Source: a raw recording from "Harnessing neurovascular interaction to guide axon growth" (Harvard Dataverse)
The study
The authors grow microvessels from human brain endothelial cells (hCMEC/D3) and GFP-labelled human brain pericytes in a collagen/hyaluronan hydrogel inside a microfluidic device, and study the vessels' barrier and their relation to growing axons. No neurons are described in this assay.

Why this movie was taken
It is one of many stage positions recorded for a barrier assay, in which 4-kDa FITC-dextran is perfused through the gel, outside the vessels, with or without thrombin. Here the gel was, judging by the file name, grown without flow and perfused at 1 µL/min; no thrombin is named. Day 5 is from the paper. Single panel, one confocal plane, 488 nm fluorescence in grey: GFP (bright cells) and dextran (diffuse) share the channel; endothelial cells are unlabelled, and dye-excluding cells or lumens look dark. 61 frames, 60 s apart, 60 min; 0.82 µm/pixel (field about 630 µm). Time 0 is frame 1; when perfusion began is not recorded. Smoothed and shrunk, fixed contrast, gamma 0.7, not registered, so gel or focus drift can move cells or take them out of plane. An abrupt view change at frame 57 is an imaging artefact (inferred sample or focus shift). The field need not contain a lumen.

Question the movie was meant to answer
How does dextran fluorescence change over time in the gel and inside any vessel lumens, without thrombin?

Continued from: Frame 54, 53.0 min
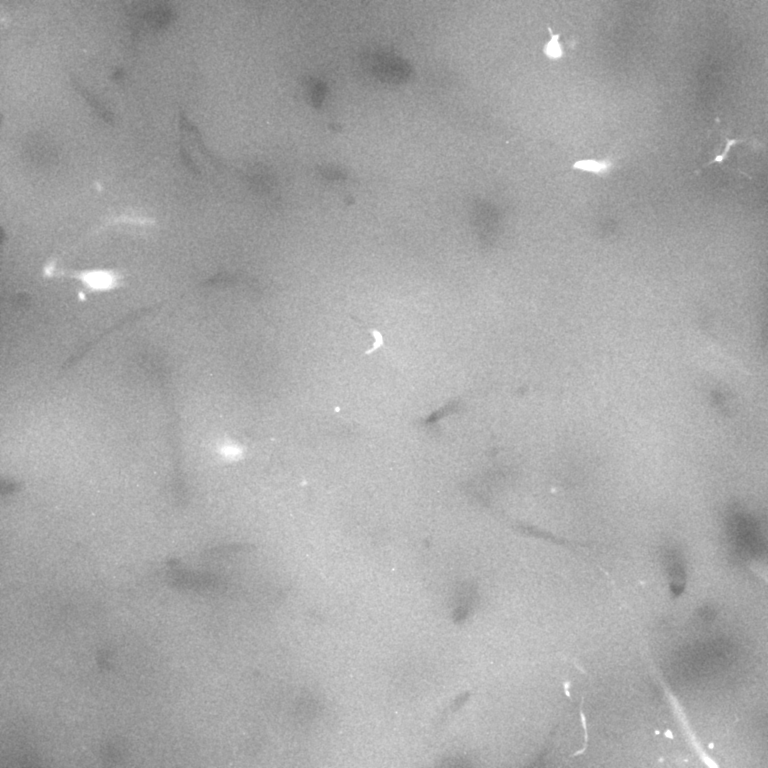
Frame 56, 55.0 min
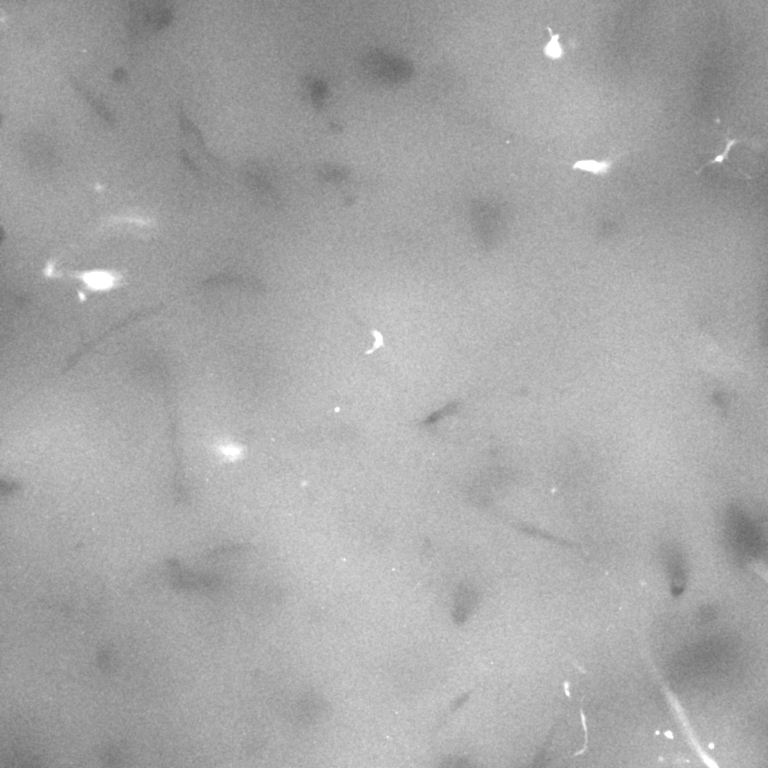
Dextran supply and the matrix remain balanced: the gel shows no rise over two minutes, and no shadow fills. The unlabelled cells therefore still exclude dye, but this adds no evidence about a vessel wall.

The cells themselves do not visibly change. The curved pericyte's side branches, the strand near the beaded process and the remaining beads vary only as much as they do from one minute to the next. The compact pericyte nearest the curved one shows a thin, curved process at its blunt end in this single frame; a fainter, broader haze lay there before, so this could be a slight focus change as easily as a new extension.

The two lines bordering the narrow loop above the left-hand pericyte keep their contrast. The loop has never shown a continuous wall, so separate cell processes with gel between them are at least as likely as a lumen.

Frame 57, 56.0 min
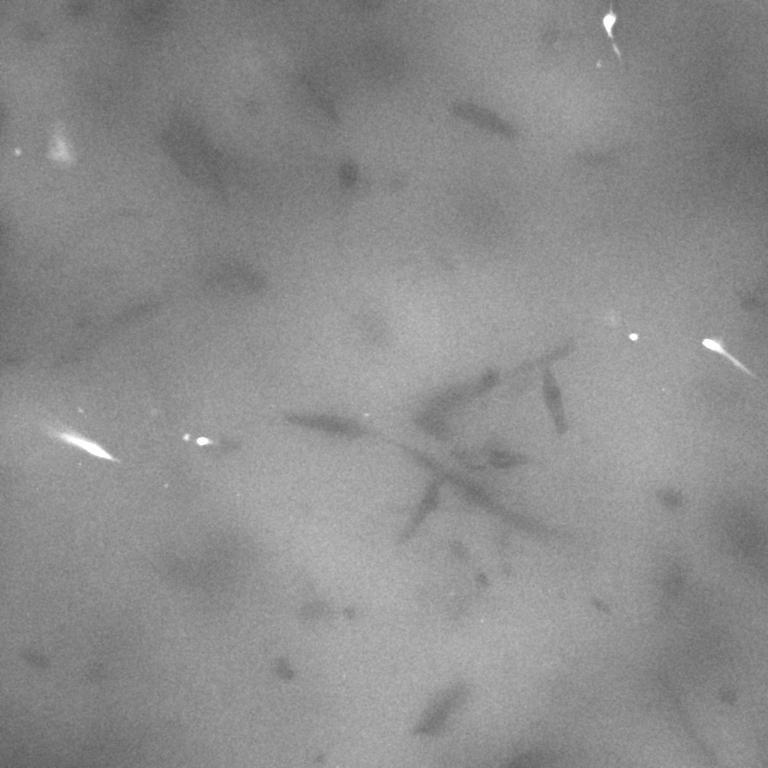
The cells have not rearranged in this minute: every in-focus pericyte is replaced at once by another set, which no migration could do, so the plane has probably jumped in depth. Other positions in the same device jump at the same minute, which also points to the focus or the device and not to these cells. Several earlier shadows, including the broad one in the lower left gel and the one below the spindle-shaped pericyte's former place, seem to persist as softer blurs at about the same positions, suggesting a mainly axial shift.

At this level, unlabelled cells are elongated and appear joined end to end, with side branches, into a cord-like group about 200–250 µm long. Part of it lies, within several micrometres, where the broad faint shadow and the dark strand lay before, so those were probably its blurred or neighbouring parts seen from the other depth. This is the clearest hint yet of endothelial network assembly, though overlap could mimic contact. One outlined segment has a paler centre, but no continuous lumen is resolved, so barrier function stays untested. The visible pericytes, spindle-shaped, tailed or compact, do not line this cord.

The cells still exclude dextran. The gel is about a fifth dimmer, which cannot be read as clearance across different planes. The same dim and bright regions persist at this depth, so the earlier residual slope is probably mostly a fixed feature, such as dye-poor structures along the light path or uneven detection, and not a gradient still being closed.

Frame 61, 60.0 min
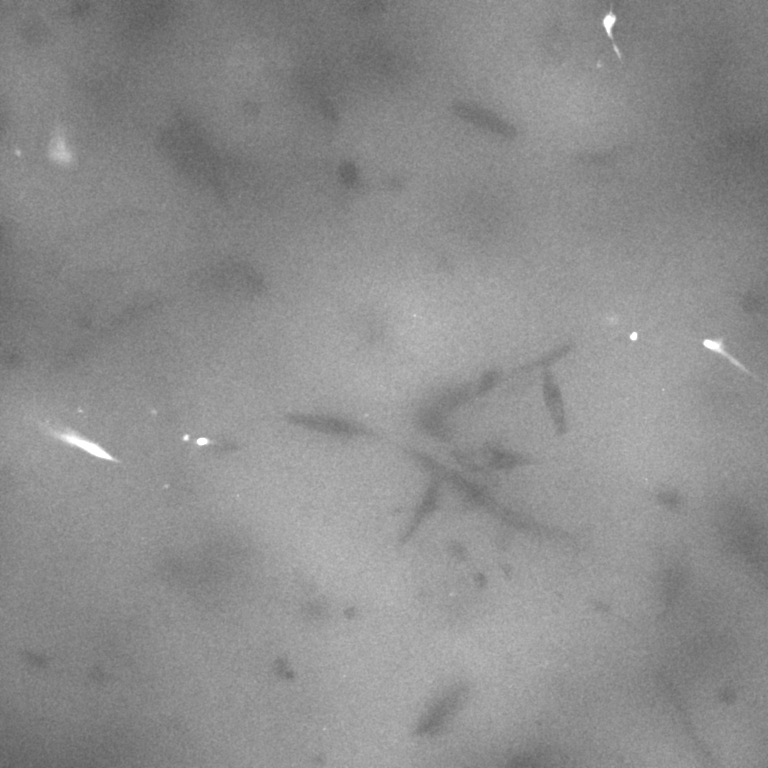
The unlabelled cells and dextran hold steady at this new depth. Over four minutes the gel shows no sustained rise beyond flicker, and the cells still exclude dye.

The elongated cells keep their cord-like arrangement, so it is a stable structure at this depth and not a product of the jump itself. In its upper arm, a thin strand runs between a broad cell and the T-shaped branch with unchanged contrast throughout. It is probably a process bridging neighbours, as endothelial cells often make when assembling networks, and nothing here shows it forming. This arm remains poorly connected to the diagonal cord. The paler segment still has no continuous lumen, and the pericytes stay in place, away from the cord.

Overall, the movie shows rapid dextran loading of the matrix, a long slow rise and then a plateau reached only about ten minutes before the jump, with persistent exclusion by cells. With no lumen resolved, it measures gel loading but cannot show whether an endothelial barrier was tight or leaky.

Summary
The gel is a simplified brain microvessel bed: unlabelled endothelial cells that can form tubes, and GFP-labelled pericytes that can support them, in a permeable matrix. At 0 min the matrix held little dextran. Dye loaded from one side, fastest at about 2–5 min, when the gel reached nearly half of its later maximum. Loading then slowed abruptly, and the gel rose slowly and increasingly evenly until about 45 min (roughly 76% of maximum at 21 min, 85% at 29 min and 93% at 37 min), with a plateau only at about 45–55 min. The cells and gel were pushed about 6 µm away from the dye-rich side at 3 min and mostly sprang back at 5–8 min, as the steep phase ended. This fits a brief push of fluid during early loading, followed by diffusion, slow flow or both, although flow was not measured. Brightness differences across the field stopped changing after about 21 min, persisted through the change of depth, and differed in neighbouring positions, so they are probably mostly fixed local features and not a remaining dye gradient.

As dye surrounded them, unlabelled cells appeared as shadows and kept excluding it. Apart from the push and recoil, pericyte bodies stayed in place until 55 min. One small spindle-shaped pericyte left the plane by about 29 min while other cells and processes sharpened, which slow axial drift explains better than growth and retraction. At 56 min the plane probably jumped in depth, as it did at the same minute in neighbouring positions, showing elongated unlabelled cells in a cord-like group that persisted to 60 min. No continuous, walled lumen was resolved in either plane.

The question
The movie answers this partly. Without thrombin, dextran fluorescence in the gel rose steeply, then slowly for some 40 min, and levelled off; frames at 0, 5, 21, 37 and 45 min show this. The 56–60 min frames cannot extend that curve quantitatively because the plane changed and the gel became about a fifth dimmer. For lumens, the movie gives no answer. Dark regions stayed darker than the gel by a nearly constant proportion after the early minutes, but they are mostly cell-sized or blurred and could be solid cells. The narrow loop visible from about 29 min, the pale band in the rounded lobe and the paler cord segment at 56–60 min are not proven lumens. Persistent shadows therefore show dye exclusion by cells, and neither a tight nor a leaky vessel barrier.

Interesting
1. Unlabelled cells form a cord-like, branched group at 56–60 min, with a thin strand apparently bridging neighbours. It could be an early endothelial network before lumen opening. Confidence is moderate for the arrangement and low for true contacts, since overlap could mimic them. A z-stack with CD31, VE-cadherin and ZO-1 staining would test this.

2. The visible pericytes do not line that cord. Recruitment may be incomplete, or pericytes may lie above or below it, or some may have lost GFP and be among the dark cells. Confidence is low from one plane. Staining PDGFRβ and NG2 with CD31 in three dimensions, and comparing days and flow conditions, would distinguish these.

3. A dark strand meets a beaded pericyte process (8–55 min), and the strand and its neighbouring broad shadow lie close to where the cord appears at 56 min. The strand may therefore belong to the cord, which would make this a candidate endothelial–pericyte contact; one cell's partly GFP-poor process or chance crossing are also possible, and beading could reflect stress. Confidence is low. A z-stack, membrane labels for both cell types, N-cadherin staining and a viability dye would test it.

4. The matrix was displaced and recoiled in step with the fastest dye loading. A pressure or flow pulse could explain both, as could handling of the device when perfusion was started. Confidence is high for the movement and low for its cause. Inert beads in the gel and a recorded inlet pressure would test it.

